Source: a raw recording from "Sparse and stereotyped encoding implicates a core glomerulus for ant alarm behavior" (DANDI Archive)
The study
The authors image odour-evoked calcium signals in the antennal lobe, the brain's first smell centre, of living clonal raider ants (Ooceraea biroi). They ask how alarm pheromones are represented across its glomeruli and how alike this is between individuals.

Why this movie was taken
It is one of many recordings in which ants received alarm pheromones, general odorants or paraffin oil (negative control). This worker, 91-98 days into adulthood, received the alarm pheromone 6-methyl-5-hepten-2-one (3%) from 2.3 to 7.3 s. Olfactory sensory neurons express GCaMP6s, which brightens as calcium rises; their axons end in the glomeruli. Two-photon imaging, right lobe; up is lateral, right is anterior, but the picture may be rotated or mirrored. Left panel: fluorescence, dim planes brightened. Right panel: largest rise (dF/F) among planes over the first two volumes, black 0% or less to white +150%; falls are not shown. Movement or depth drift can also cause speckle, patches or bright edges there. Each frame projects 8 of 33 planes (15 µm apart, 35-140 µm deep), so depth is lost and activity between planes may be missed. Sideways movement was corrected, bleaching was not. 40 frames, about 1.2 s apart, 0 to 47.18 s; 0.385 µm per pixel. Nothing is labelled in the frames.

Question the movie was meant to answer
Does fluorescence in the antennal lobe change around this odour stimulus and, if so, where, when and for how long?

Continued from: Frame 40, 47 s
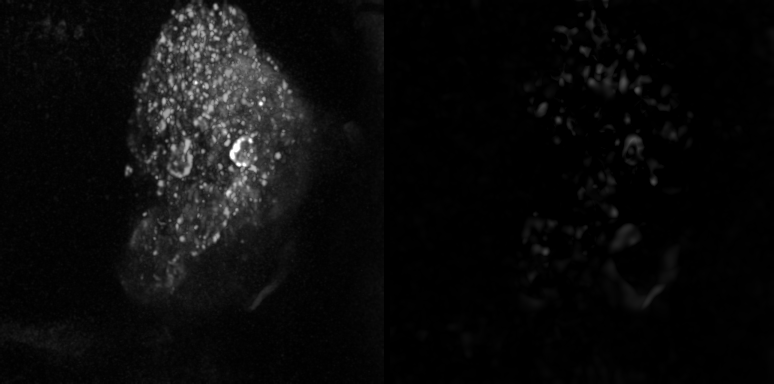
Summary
Olfactory sensory neurons carry odour signals from the antenna to glomeruli in the antennal lobe. When they fire, calcium should enter their terminals and brighten GCaMP6s in fixed, glomerulus-sized patches. At 0 s the terminals formed a densely packed, granular lobe with a few ring-like profiles.

One of these, a ring-shaped cluster of dense terminals about 11 µm across, brightened slowly and stayed bright. Relative to the rest of the lobe it was unchanged until 5 s, up about 10% at 6-7 s, 17% at 8 s, 30% at 12 s and 40% by 16 s, peaked near 55% at 30 s, and was still up about 40% at 47 s.

Around it the brain moved repeatedly in depth. Weak dF/F spread from 2.4 s, and a compact edge patch appeared at about 3.6 s, was strongest from 11 to 28 s and was gone by 46 s. At 19, 25 and 34 s it faded just as a curved band appeared outside the lobe. Most upper-lobe dF/F vanished at 46 s and returned at 47 s, whereas the dense terminals kept their rise.

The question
The movie probably answers yes, for one glomerulus. Fluorescence rises in the dense terminals from about the end of the 2.3-7.3 s stimulus and outlasts the recording, with only a slight decline. The rise passes smoothly through the depth shifts. The same cluster rises, from about 8 s, in a second recording of this ant with 3% 6-methyl-5-hepten-2-one, and a cluster in the same region rises late in three other ants given 3% or 48%. It stays nearly flat when this ant receives isopropanol, which argues against drift, laser light or the air switch as the cause. I have moderate confidence that it is sensory calcium; without a paraffin-oil recording, the solvent is not excluded.

The start lags the nominal onset by about 4 s. In a related study by this laboratory, redirecting air through the odour vials had a 3 s delay (PMC11265976); whether the times here already include it is unknown.

The other changes mostly follow brain movement. The compact edge patch's rapid swings do so clearly; a weak, slower calcium component is possible, but this ant's second recording shows no matching patch. A two-volume baseline, movement and unshown planes could hide other weak responses.

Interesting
1. One glomerulus seems to load calcium over some 20 s and hold it long after a 5 s pulse. Lingering odour, persistent firing or slow calcium clearance could each do this (low confidence in which). Only a few of about 500 glomeruli respond to the alarm pheromones tested in that related study (PMC11265976), so this could be one of them, though I cannot identify it. Paraffin-oil trials, a measured odour time course at the antenna, longer recordings and a calcium-insensitive red marker would separate the causes.

2. Two ring-like profiles persist, but only one brightens, so sensory axons concentrated at a glomerulus's rim do not by themselves produce the signal (moderate confidence in the rings). High-resolution stacks with synaptic and projection-neuron labels would show where these axons end.

3. The brain keeps returning to similar depths, with a larger shift near 7 s. Muscle or haemolymph pumping could move it, and alarm pheromone might increase this (low confidence, since movement continues long after odour). Faster imaging with body video, a longer baseline and oil controls would show whether movement follows odour.

